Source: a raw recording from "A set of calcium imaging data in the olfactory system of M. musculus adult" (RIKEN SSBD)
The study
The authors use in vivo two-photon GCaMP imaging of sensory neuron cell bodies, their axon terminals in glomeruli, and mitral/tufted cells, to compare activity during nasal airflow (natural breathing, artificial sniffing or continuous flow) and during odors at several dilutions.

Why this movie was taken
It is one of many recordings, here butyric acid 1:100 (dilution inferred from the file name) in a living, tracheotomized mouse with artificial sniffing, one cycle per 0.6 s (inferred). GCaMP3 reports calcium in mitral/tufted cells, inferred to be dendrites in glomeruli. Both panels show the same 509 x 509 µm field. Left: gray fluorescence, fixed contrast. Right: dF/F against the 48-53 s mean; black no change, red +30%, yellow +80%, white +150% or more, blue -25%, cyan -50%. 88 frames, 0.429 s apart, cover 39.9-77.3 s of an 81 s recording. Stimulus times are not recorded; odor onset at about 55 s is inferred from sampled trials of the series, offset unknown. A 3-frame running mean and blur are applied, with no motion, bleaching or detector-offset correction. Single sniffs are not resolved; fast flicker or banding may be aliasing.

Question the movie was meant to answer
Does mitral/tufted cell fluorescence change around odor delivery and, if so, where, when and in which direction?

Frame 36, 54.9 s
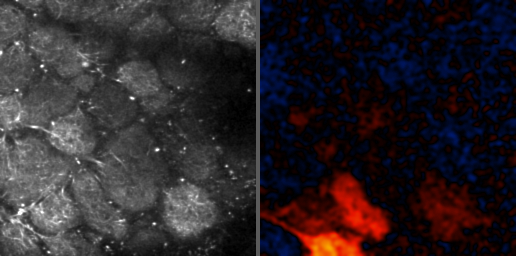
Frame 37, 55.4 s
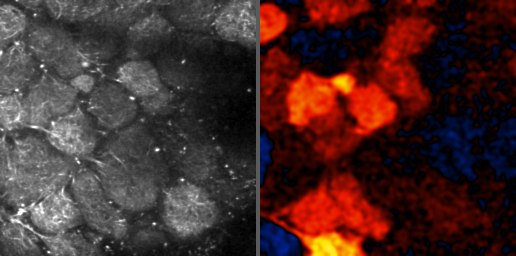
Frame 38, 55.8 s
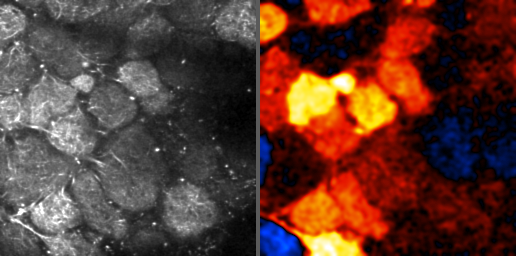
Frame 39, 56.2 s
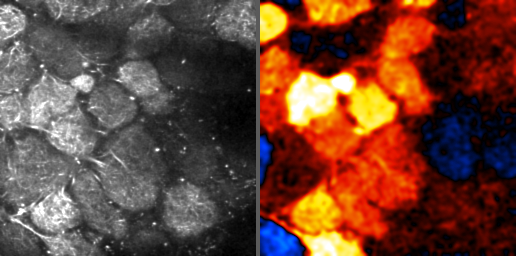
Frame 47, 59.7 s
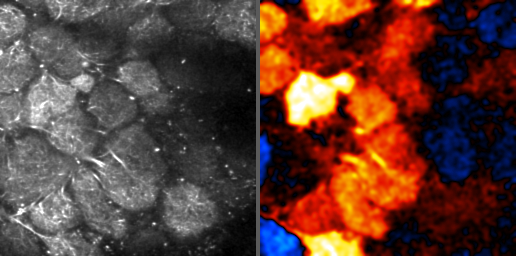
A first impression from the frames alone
The oval glomerulus is late both to switch on and to switch off, which argues against low receptor sensitivity as the cause. Seen: the oval tuft is near reference at 55.4 s and fills in only at 55.8-56.2 s, after the narrow neighbour. At the inferred offset it still holds about +30% at 67.8 s, when the narrow one is already below reference, and it reaches baseline only at 68.7-69.1 s. Inference: if odor concentration rises and falls smoothly, a high-threshold receptor should start late but stop early. Lag at both ends instead looks like a delayed or low-pass process, such as slow receptor or odor kinetics in its part of the epithelium, polysynaptic recruitment through tufted cells, or slow calcium clearance. This revises the summary's suggestion of lower sensitivity. The two glomeruli share some scan lines, so scan timing cannot explain all of the lag.

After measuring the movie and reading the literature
One glomerulus starts and stops late to odor
In 3 of 3 trials of one odor in one field of one mouse's smell centre, a large glomerulus switched on about 0.3 s after the one touching it and off about 0.5-0.7 s after it, which a merely less sensitive receptor would not produce on its own; the actual cause is untested.

The tests that could name the cause cannot be run: there are no axon-terminal, dilution, blank or second-animal movies, and no stimulus or sniff trace. What follows concerns one glomerulus in one field, in 3 of 3 trials.

Seen: the mitral/tufted tuft of the large oval glomerulus reaches half of its butyric acid response 0.34, 0.26 and 0.29 s after the narrow glomerulus touching it, and falls to half 0.70, 0.53 and 0.54 s after it. Shared scan rows give the same result, with pixel-bootstrap intervals above zero. Against seven sustained glomeruli it is later at half rise and half fall in 21 of 21 comparisons. Adding three transient or rebounding glomeruli gives 30 of 30 at onset and 28 of 30 at offset; the centre glomerulus outlasts it, and the lower-left one is later in one trial.

Could processing make it? The movie is a three-frame mean at 0.43 s. All regions share it, the lag survives an approximate inversion, and simulated sniff-phase shifts move half-times by at most 0.14 s. It is unlikely to be a processing artefact. Exact delays below one frame should not be overread.

Against low sensitivity: in a sniff-sampled simulation, a higher threshold alone delays onset by 0.29 s but advances offset by 0.35 s, and adaptation applied to both units does not reverse this. The reader's argument therefore holds for threshold acting alone on a shared odor profile. It does not exclude low sensitivity at onset with something else at offset.

Delay or low-pass? Not settled. A delayed copy of six other glomeruli fits the onset better in 12 of 18 pairs, with 4 ties, and the offset in 12 of 18; in the main movie a low-pass fits the fall better in 5 of 6. In that movie the fall does not start later than in the narrow neighbour on shared rows. Slow calcium clearance gives both lags in simulation, so it stays open. Slow or delayed sensory drive is my preferred cause, by inference from published work; circuit gating is the next.

Late on with late off is not a rule: without the oval, glomeruli show no consistent relation.

The nearest paper opened, PMC8059884, already reports glomeruli with slow rises and prolonged returns under the same odor; PMC6397951 maps persistent and slow-rising ones. What remains is a repeatable example in which the two lags sit in one tuft and speak against a threshold-only account. The source paper's text was not available.

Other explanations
1. Slow calcium clearance or another low-pass in the tuft, about 20%. I earlier rated this near excluded from step-like fits; the direct test does not allow that. Modelling the oval as a delayed versus low-passed copy of six other glomeruli in 3 trials (18 pairs): onset fits better with delay in 12, tie 4, low-pass 2; offset with delay 12, low-pass 6, and low-pass wins 5 of 6 in main. Differences are small. Low-pass tau 0.1-0.9 s on, 0.3-0.9 s off; delay 0.09-0.60 s on, 0.30-0.75 s off.
2. Circuit gating, about 18%: early lateral inhibition delays onset, release or lingering excitation prolongs it. For: neighbours peak early then relax and several change sharply at offset. Against: no clear rebound in the oval; blocking polysynaptic excitation only modestly altered M/T glutamate input in published work. Untested here.
3. Lower sensitivity at onset plus a separate cause at offset, about 12%. Not excluded with one dilution; threshold alone has the wrong off sign.
4. Measurement: scan order excluded by shared rows; running mean is identical for all regions and the lag survives its approximate inversion; simulated within-sniff phase shifts of 0.2-0.4 s change half-times by at most +/-0.14 s. Drift and centre spill negligible.
5. General late-on/late-off rule: rejected. Grid-pixel rho 0.62-0.69 is pseudoreplicated; by glomerulus without the oval rho is -0.21/0.04/0.29.

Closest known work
Nearest: PMC8059884 (opened, passages). Glutamate on M/T dendrites; the same odor gives glomeruli with different latency and duration, including slow facilitating rises and increases that return slowly after odor offset. Same: glomerulus-specific slow on / slow off. Left as new: only the pairing of on-lag and off-lag in one tuft, used as a test against threshold, with GCaMP3 and butyric acid; I did not find that in the passages read.
PMC6397951 (opened): maps with early, persistent and slow-rising glomeruli; juxtaglomerular cells, aldehydes, no threshold test in passages read.
PMC6768483 (opened, passages): receptor input slower in anterior-medial bulb, discussed with airflow; rise times, not offset, in passages read.
PMC6597857 (opened, passages): M/T latency and duration diversity exceeds that of sensory input; single inhalations.
PMC8578712 (opened, passages): blocking polysynaptic excitation has modest effects on input dynamics.
PMC3578271 (opened, passages): true OFF responses in juxtaglomerular neurons.

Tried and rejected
Rejected as cause: scan-line timing, running mean, drift, saturation, duplicate frames, within-sniff phase/aliasing by simulation, post-odor dip of the neighbour, centre spill, threshold alone by simulation. Rejected as claim: that late-on glomeruli are generally late-off; that the oval is the last to switch off in the whole field; that slow clearance is excluded. The running-mean inversion is noisy; fitted time constants of 0.03 s are at a bound and are not relied on.

